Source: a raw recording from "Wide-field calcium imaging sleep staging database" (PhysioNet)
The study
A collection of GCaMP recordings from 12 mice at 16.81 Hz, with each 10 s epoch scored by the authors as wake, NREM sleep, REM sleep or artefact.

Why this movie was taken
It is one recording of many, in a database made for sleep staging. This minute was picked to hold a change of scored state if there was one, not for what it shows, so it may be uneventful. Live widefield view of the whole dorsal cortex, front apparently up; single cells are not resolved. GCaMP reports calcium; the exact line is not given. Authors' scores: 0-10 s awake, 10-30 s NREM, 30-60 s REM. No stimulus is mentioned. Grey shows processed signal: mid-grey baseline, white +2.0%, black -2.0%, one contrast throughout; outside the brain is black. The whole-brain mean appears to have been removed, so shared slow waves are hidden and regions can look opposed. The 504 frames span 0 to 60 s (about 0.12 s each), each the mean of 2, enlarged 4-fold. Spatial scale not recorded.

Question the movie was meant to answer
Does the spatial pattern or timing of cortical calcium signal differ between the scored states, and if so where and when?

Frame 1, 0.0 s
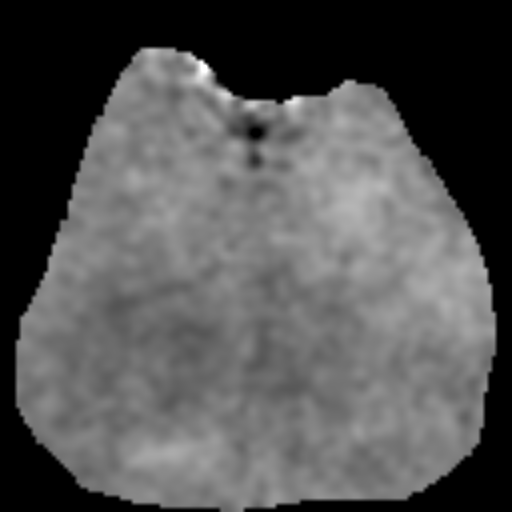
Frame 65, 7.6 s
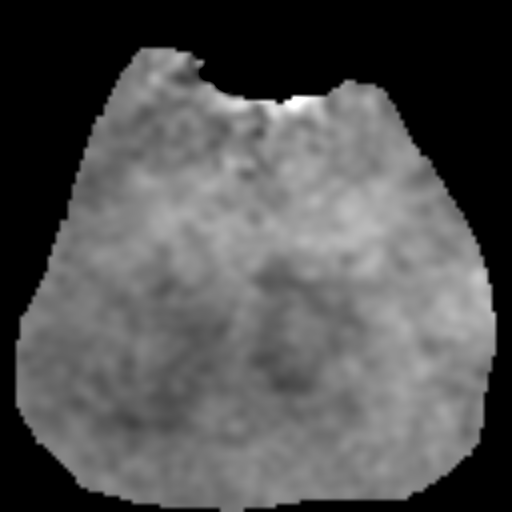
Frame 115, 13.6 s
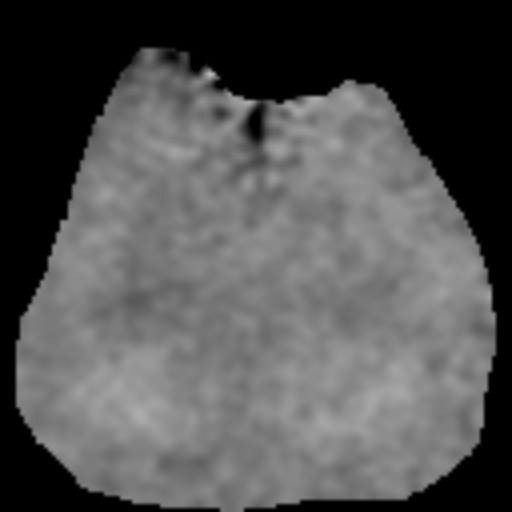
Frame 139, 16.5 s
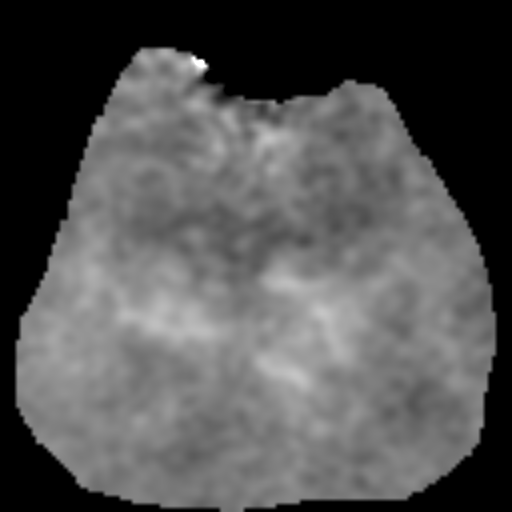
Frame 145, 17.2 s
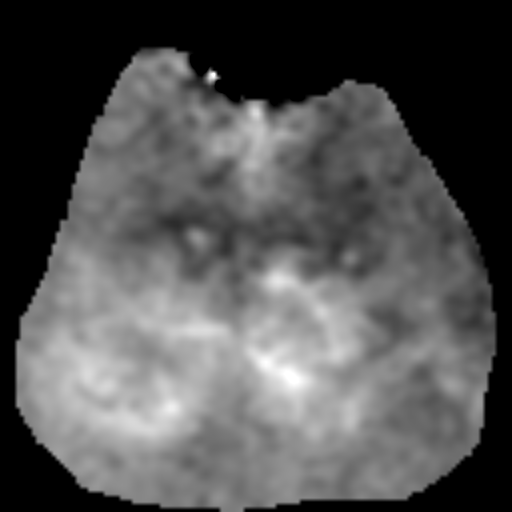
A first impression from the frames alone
The wake map looks like a fine-grained negative of the REM map, as if one spatial mode crosses zero. Seen: several small structures keep their place but change sign. A thin oblique line in left somatosensory cortex is low at 0.0 and 3.3 s and raised at 37.6-58.1 s. Two small spots in right parietal and retrosplenial cortex are low at 6.8-7.6 s and raised at 17.2, 31.0 and 44.1 s. A posteromedial left visual spot is low at 8.5 s and raised at 51.3-59.9 s. The notes describe broad wake and REM maps as near opposites, but not this match in detail. Inference: much of the reported wake/REM difference may be one pattern with a changing coefficient rather than different networks taking over. Because a vessel-like line flips too, that pattern may include residual haemoglobin signal, overcorrection, or uneven expression scaling a neural signal. Subtracting a temporal mean would by itself make one dominant mode appear with both signs.

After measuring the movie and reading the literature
One brain map flips sign between wake and REM
In this one recording the wake map of the mouse cortex is, down to small details, a weaker negative of the REM map, because one spatial pattern rises and falls around a baseline set by the processing; the sign does not mark wakefulness in other recordings of the same mouse.

What could not be tested comes first. There is no raw or reflectance image and no version without baseline or global-mean removal, so the cause of the pattern is unknown. The wake-to-REM comparison itself rests on one recording of one mouse.

Seen. In scored wake, parietal, retrosplenial and visual cortex lie below baseline and frontal cortex above; in REM the reverse. The inversion extends to small structures: the maps correlate at -0.88, and at -0.72 after broad structure is removed, against about zero for displaced maps. Of 89 fine extrema chosen from REM alone, 79 have the opposite sign in wake, including all four named structures.

One pattern with a changing amount explains this best. One component holds 74-82% of variance and crosses zero near 15 s, inside scored NREM, not at the 10 s boundary. A baseline-free check agrees: the change out of the wake map matches five of five later, separate changes, at 0.69-0.82 broadly and 0.55-0.65 in fine detail. The same map leads in two of three other recordings of this mouse, neither with REM, and is a minor component (11%) in the third. Frames chosen from one hemisphere and tested in the other show both signs within one stretch of NREM (-0.76/+0.92) and within wake (-0.51/+0.67).

Could processing produce it? The sign, yes. Re-referencing to 0-5 s removes the fine inversion (+0.20), so 'negative' means only 'below the chosen baseline'. Subtracting a per-frame mean cannot create the fine match, because the high-pass filter removes it, but per-pixel regression of a global signal, or uneven gain, could leave such a map. The shared fine pattern in the baseline-free test is not made by the baseline.

Against a state reading: only 5 of 13 wake epochs in this mouse are negative, one is +0.76; fine wake and NREM maps elsewhere correlate positively (0.92, 0.81), and Ms11 wake and REM do too (0.51). Within the first ten seconds the leading fluctuation is a different pattern, and a one-pixel shift improves the match, showing slight motion.

The pattern is concentrated below 0.5 Hz, where blood signals also live, and blood volume rises in sleep (PMC7758068). Fine and broad parts are synchronous within 0.12 s, with weak signal up to 4 Hz; this argues only against a delayed vascular copy.

The broad effect is in print: PMC9653484 describes REM-like and REM-opponent frames along one component, wake leaning opponent and NREM alternating. Only the fine-detail extension, in one mouse, is left, and a dominant mode would predict it. No source paper was found.

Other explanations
1. Haemoglobin residue or over-correction contributes substantially (about 40%). For: signal is concentrated below 0.5 Hz and PC1 of faster bands mostly lacks the fine map; blood volume rises strongly in NREM and REM (PMC7758068). Against a delayed vascular copy: fine and broad parts are synchronous within 0.12 s, though both could be vascular. Variance along the fine map is 12-24 times the shifted-map median at 0.5-1 Hz and 2-4 times at 1-4 Hz.
2. Uneven expression or gain on one global signal, made two-signed by global-mean removal (about 35%). A noise-based brightness proxy explained under 1.5% of fine structure but was itself unreliable at fine scale (r=0.16): uninformative.
3. Baseline choice alone makes the SIGN (very likely, about 85%): re-referencing can remove the inversion. It cannot by itself make the shared fine map in the baseline-free test.
4. Motion of a static image as main cause (about 5%): x-derivative explains 6% of the wake fine map, the negative of the REM map 54%. In fc12, however, PC1 matches the REM fine map only at a 3-px displacement (0.41), which may reflect motion.
5. Distinct networks (about 15%): compatible with the different within-wake PC1, but does not predict pixel-level inversion.
6. Noise: excluded by split-half and shift tests.
These overlap and need not sum to 100%.

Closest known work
Nearest, PMC9653484 (passages read; figures not viewed): cortex-wide GCaMP in mice, whole-recording mean baseline, global signal regression. PC1-REM is an occipital (retrosplenial-visual) pattern; frames are REM-like or 'REM-opponent' (REM 23:1, wake 1:3.2, NREM 1:1.1), and NREM oscillates between them. Same: one axis with both signs, REM positive. Differs: large vessels masked; wake generally not similar to PC1-REM outside drowsy states; no fine-grained inversion test in the passages I read. Text on its Fig. 5c-e suggests that figure shows the broad effect. Left as new: only that the inversion extends to fine detail, in one mouse.
PMC7758068 (passages read): large blood-volume and arteriole increases in NREM and REM; no calcium sign test in those passages.
PMC12119086 (passages read): heterogeneous haemodynamic occlusion of GFP fluorescence in behaving mice.
PMC4923135 (abstract only): global signal regression may introduce spurious negative correlations in fMRI.

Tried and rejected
- Noise-variance proxy for brightness or vessels: unreliable at fine scale.
- Motion-derivative account: explains little.
- Delayed vascular copy in the fine detail: no lag beyond one frame.
- Wake-locked negative sign: rejected, 5 of 13 wake epochs negative.
- Circular frame selection in my decile test: checked by selecting in one hemisphere and testing in the other; effect survives in fc6 and fc8.
- Per-frame constant added before high-pass filtering: fine r unchanged at -0.74, as arithmetic requires.
- Not possible: raw fluorescence, reflectance overlay, data without baseline or global-mean removal.

